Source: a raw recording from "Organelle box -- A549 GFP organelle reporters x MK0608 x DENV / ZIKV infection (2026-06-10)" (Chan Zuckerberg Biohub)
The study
Live A549 human lung adenocarcinoma cells, each well carrying one GFP organelle marker and one mCherry virus reporter, are imaged with or without dengue or Zika virus, and with MK-0608 (an inhibitor of viral genome replication) or its solvent DMSO.

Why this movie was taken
It is one of 9 fields of the uninfected, drug-treated control (well 04, MK-0608 30 µM), to compare with uninfected DMSO and Zika-infected wells. Top left: GFP-TOMM20, mitochondrial outer membrane, archive maximum projection that may not span the cells' whole depth. Top right: label-free phase, one plane. Bottom left: mCherry pAL17, a ZIKV translocation sensor; from general knowledge, not the record, such sensors are anchored in the endoplasmic reticulum and enter the nucleus when cut by viral protease. Bottom right: merge, GFP green, mCherry magenta. Four frames at 0, 6, 12 and 18 h after the first; time of drug addition not stated. 0.352 µm per pixel; spinning-disk confocal. Fixed contrast, gamma 0.7; brightest parts can saturate. No bleaching, drift or focus correction. Cells can move, divide or detach unseen between frames; fields may overlap.

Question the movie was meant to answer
Without virus but with MK-0608, do the mitochondrial marker, the sensor's location and brightness, and the cells change over 18 h, and if so how?

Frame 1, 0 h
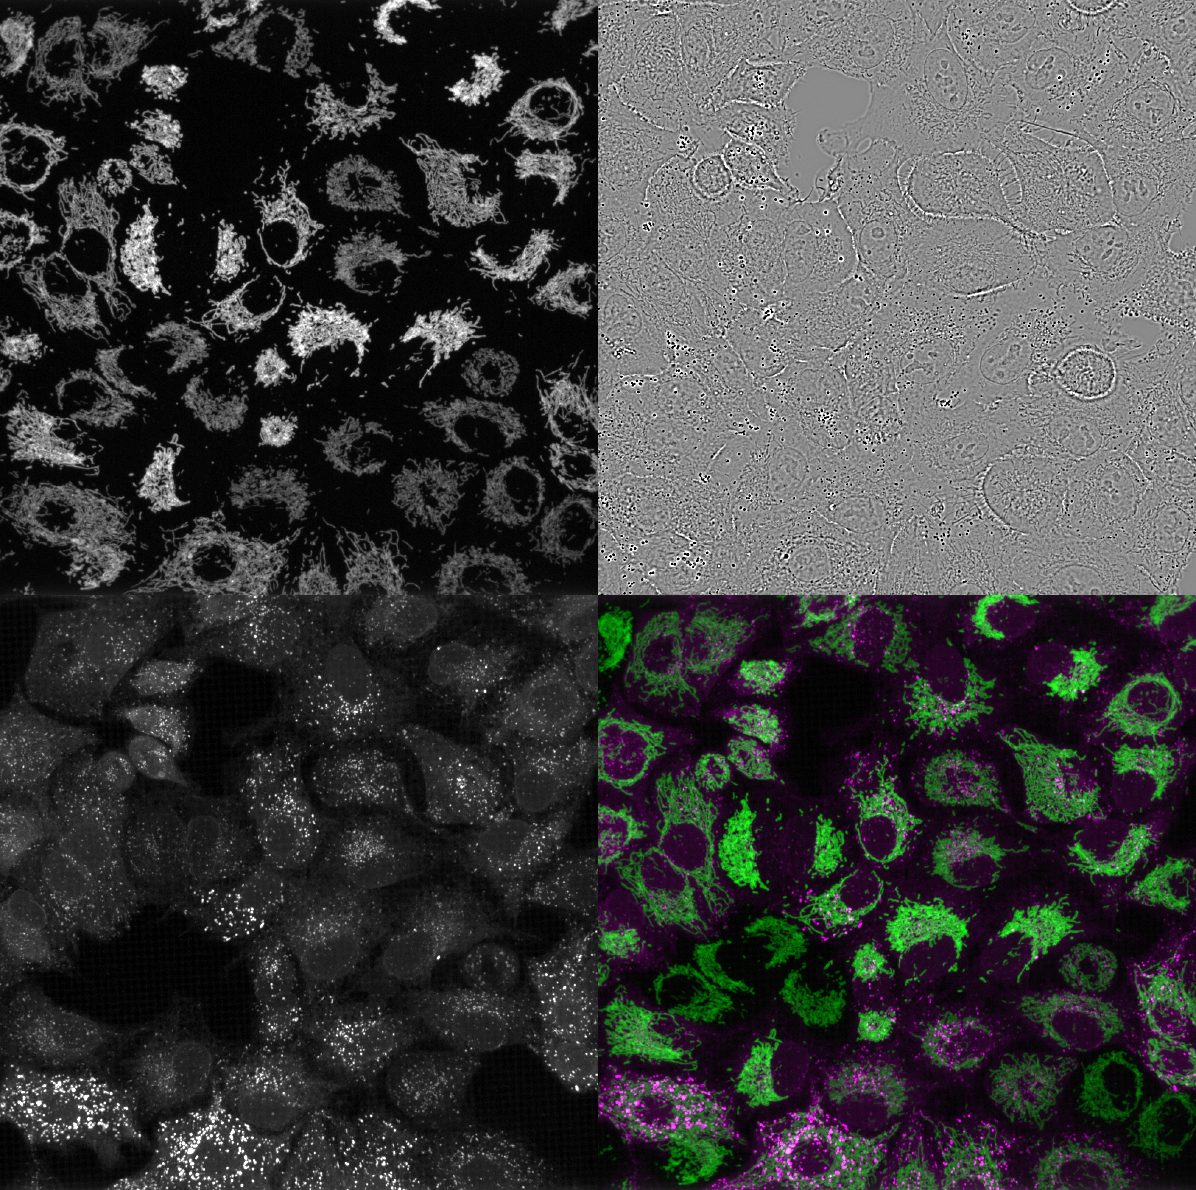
These A549 lung epithelial cells carry GFP on TOMM20, a receptor of the import complex through which mitochondria take in proteins made in the cytosol, so the marker outlines a network continually reshaped by fusion, fission and transport. The pAL17 sensor, if built like similar reporters, stays tethered to the ER until viral protease frees its mCherry to enter the nucleus (PMC9640912). MK-0608 is a 2'-C-methyl nucleoside aimed at viral RNA polymerase. With no virus to block, this well asks what the drug does to the host; the triphosphate of the related 2'-C-methyladenosine stops human mitochondrial RNA polymerase in the test tube (PMC3499576), making mitochondria a sensible place to look.

The cells form a nearly confluent sheet with one clear gap, and they are dividing or have just divided. One rounded cell holds a ring of mitochondria around a sensor-poor centre, as expected in mitosis, and two touching nuclei near the centre have small, compact mitochondrial clusters at their opposite ends, probably recent daughters. Most mitochondria form threadlike networks ringing the nucleus or gathered on one side of it, with no widespread fragmentation, although dense clusters in some bright cells hide individual tubules. The sensor varies greatly between cells: a few near the lower edge are very bright, while some TOMM20-positive cells have almost none. It appears as diffuse signal, rims around some nuclei that fit an ER membrane anchor, and puncta, perhaps lysosomal mCherry or aggregates. Most nuclei already carry diffuse signal about as strong as their surroundings, so without virus the background for judging cleavage is not zero. One time point cannot show a drug effect.

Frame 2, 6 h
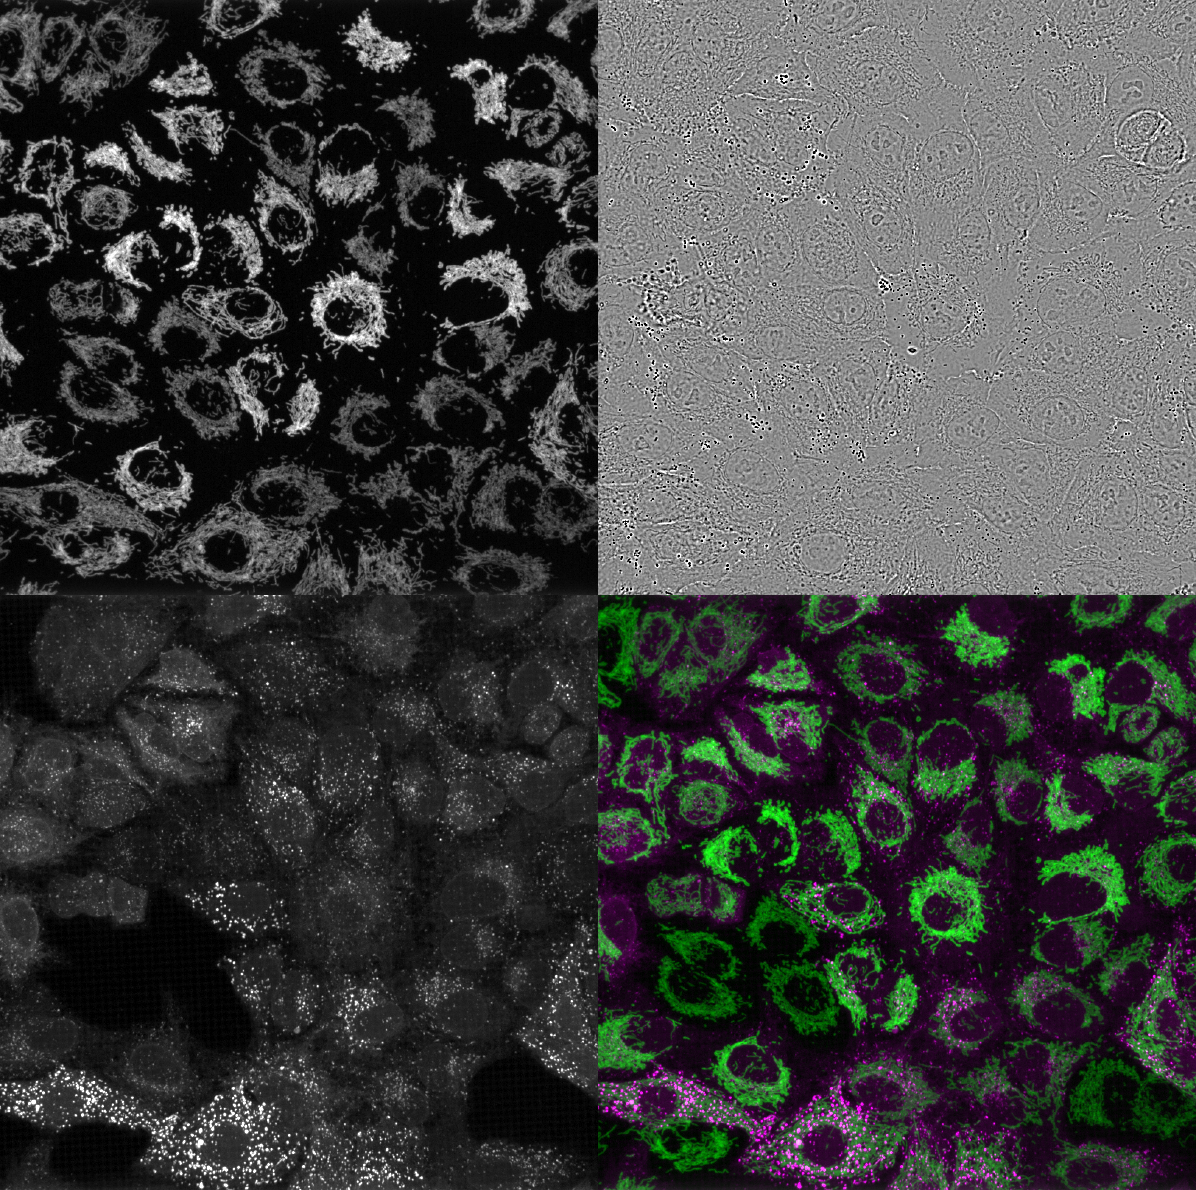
The A549 cells remain motile and keep cycling with MK-0608 present. The open gap, about 350 µm² of bare substrate at 0 h, has been covered, most likely by neighbours spreading and migrating into it, and the rounded cells seen earlier have either flattened or left. In another part of the sheet a rounded pair now meets at a straight boundary, each half holding its own small mitochondrial ring. This fits late cytokinesis, when daughters have inherited mitochondria but not yet respread, so the drug has not blocked division in every cell. The two compact clusters near the centre at 0 h have opened into larger crescents beside touching nuclei, as daughters would when they respread.

Mitochondria have been repositioned, and some cells have a fuller ring around the nucleus, yet most networks remain tubular with no general fragmentation or loss of TOMM20. That argues against gross mitochondrial damage so far, but TOMM20 is nuclear-encoded and cannot report mitochondrial transcription or respiration.

The pAL17 sensor shows no clear nuclear accumulation. Puncta in the brightest lower cell keep the same typical width, about 1 µm; that area looks fuller partly because a sensor-rich neighbour has stretched against it. The sensor-poor cells remain dark, consistent with stable expression differences.

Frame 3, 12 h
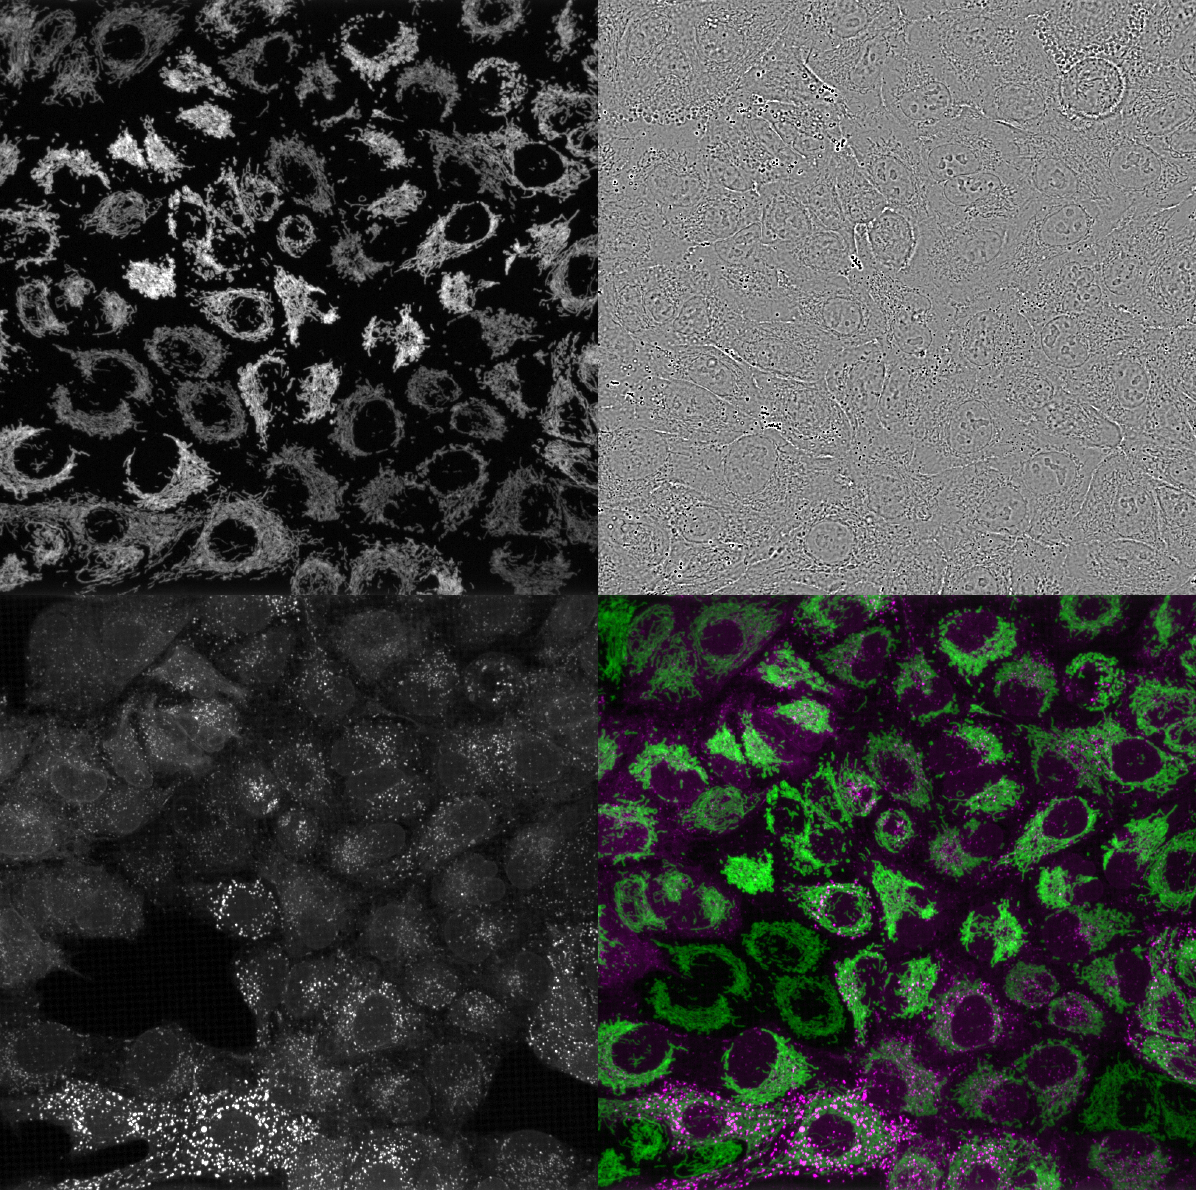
The A549 cells are still entering mitosis 12 h into the movie with MK-0608 present. A newly rounded cell holds coarse, separate TOMM20-labelled mitochondria around a sensor-poor centre. This fits mitosis, when CDK1 in other cells phosphorylates Drp1 and the resulting fission lets mitochondria be shared between daughters (PMC11977278), although early detachment or death is not excluded. The earlier paired daughters are no longer rounded, so they have probably respread. The brightly labelled ring-shaped network near the centre has been replaced by two bright clusters on either side of its former position. Together they hold about as much TOMM20 signal as the ring did, which fits partition between two daughters, but six hours is too long to prove lineage.

Mitochondria elsewhere shift around nuclei and most stay tubular. Short, swollen or beaded forms now stand out in several flattened, brightly labelled cells as well as in the rounded one, so mitosis alone does not explain them; they remain a minority and could reflect local stress, marker level or crowding.

The pAL17 sensor remains punctate and cytoplasmic in its brightest cells, with no clear nuclear gain. The sensor-poor cells stay dark while keeping their mitochondria, supporting stable expression differences rather than cell loss.

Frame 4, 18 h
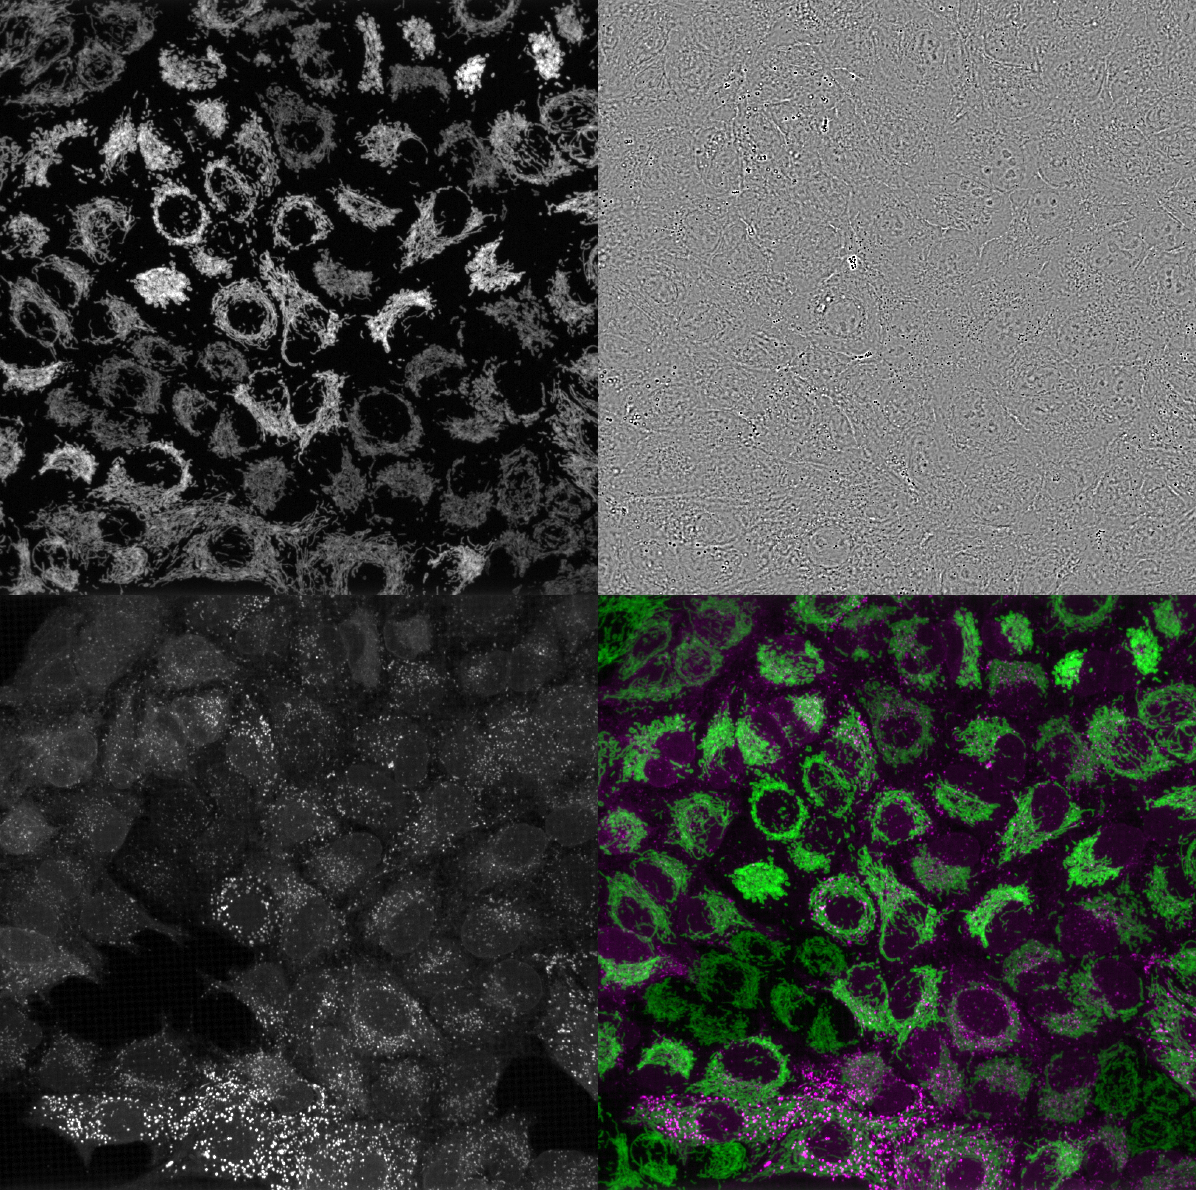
The A549 cells have kept proliferating to the last time point with MK-0608 present. In the main sensor-poor patch, four TOMM20 networks have been replaced by about seven, most of them smaller, all still nearly free of pAL17, while the patch covers no more area than before (about 2,100 µm²). Division of three of the four cells is the likeliest explanation, with low sensor expression inherited by the daughters, though immigration is not excluded. The rounded cell of 12 h is gone; at its site two nuclei now meet at a straight boundary with a compact bright mitochondrial cluster on each outer side, so it probably divided rather than detached. The two bright clusters that flanked the former central ring now spread beside separate nuclei, still consistent with daughters. The older bright pair just below them, already present at 0 h, now cups two touching nuclei.

Mitochondria are still mostly tubular, with coarse, short forms in a few cells. pAL17 remains punctate in its brightest cells, and diffuse nuclear signal relative to its surroundings is the same as at 0 h, as expected without viral protease.

Over 18 h, this field shows ongoing remodelling and probable division, from about 55 to about 80 recognisable mitochondrial networks, with no obvious mitochondrial collapse. Subtle slowing or impaired mitochondrial transcription could be missed; attributing any change to MK-0608 requires the DMSO wells.

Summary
A549 cells continually remodel their mitochondria through transport, fusion and fission; TOMM20, an import receptor on the outer membrane, outlines that network. The pAL17 sensor should stay at the ER unless viral protease cuts it. At 0 h the sheet was nearly confluent, with one gap, a rounded cell that looked mitotic, a probable pair of new daughters and mostly threadlike mitochondria around or beside nuclei. By 6 h cells had covered the gap, and a rounded pair with a straight shared boundary fitted late cytokinesis. At 12 h another rounded cell held coarse, separate mitochondria, probably in mitosis; at 18 h two abutting nuclei with compact mitochondrial clusters lay at its site. By 18 h the sheet was more crowded (about 55 to 80 mitochondrial networks, counted by eye), and four networks in the main sensor-poor patch had become about seven, most likely by division. Mitochondria kept changing position but most stayed tubular. pAL17 remained diffuse and punctate, very uneven between cells, with no new nuclear signal. The cells therefore kept moving and probably dividing in MK-0608.

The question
Partly answered. Mitochondrial arrangement changed in all four frames, but TOMM20 was not lost (mean signal rose about 14% as the field filled) and the share of signal in small fragments stayed flat, whereas it rose in a Zika-infected field. Short or beaded forms appeared in the rounded cell and in several flattened bright cells from 12 h. Diffuse nuclear pAL17 stayed about 1.3 times its surroundings at 0 and 18 h; in the infected field it rose from about 1 to about 5 times by 12 h. Strong and weak expressors persisted. The brightest sensor signal fell about 12% over 18 h, while the field mean rose slightly; bleaching, focus or turnover could explain the fall. The cells closed the gap (0 to 6 h), probably divided (in every interval) and crowded. Two uninfected DMSO fields from one well behaved similarly: TOMM20 signal rose about 20%, the brightest sensor signal fell 10 to 13%, fragment share barely changed, and in the one viewed closely rounded cells and beaded mitochondria were also present. No gross MK-0608 effect is visible, but one well per condition cannot exclude modest slowing, and TOMM20 does not report respiration or mitochondrial transcription.

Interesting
1. One pAL17-rich cell left of centre apparently stayed in place throughout. Its sparse, looping mitochondria at 0 and 6 h became a denser ring around the nucleus by 12 to 18 h. Its total TOMM20 signal hardly changed from 6 to 18 h while its mitochondrial area shrank by about 15%, which favours compaction by crowding over growth. Identity is likely; cause is still a guess. Test with 10-minute z-stacks, mitochondrial volume and a cell-cycle reporter.

2. Sensor-poor cells form a few separate patches, and the largest stays poor and the same size as its cell number rises. This suggests clones that silenced or never carried the sensor, and such cells would hide infection. Moderately sure. Test by lineage tracking, sorting and transgene PCR.

3. Bright TOMM20 cells often hold compact, one-sided mitochondrial clusters, while dim cells have open networks. Excess marker could promote clustering, or small, thick cells could simply project brighter. Low confidence. Test by comparing TOMM20 level with mitochondrial shape in full z-stacks, and against untagged cells stained for another mitochondrial protein.

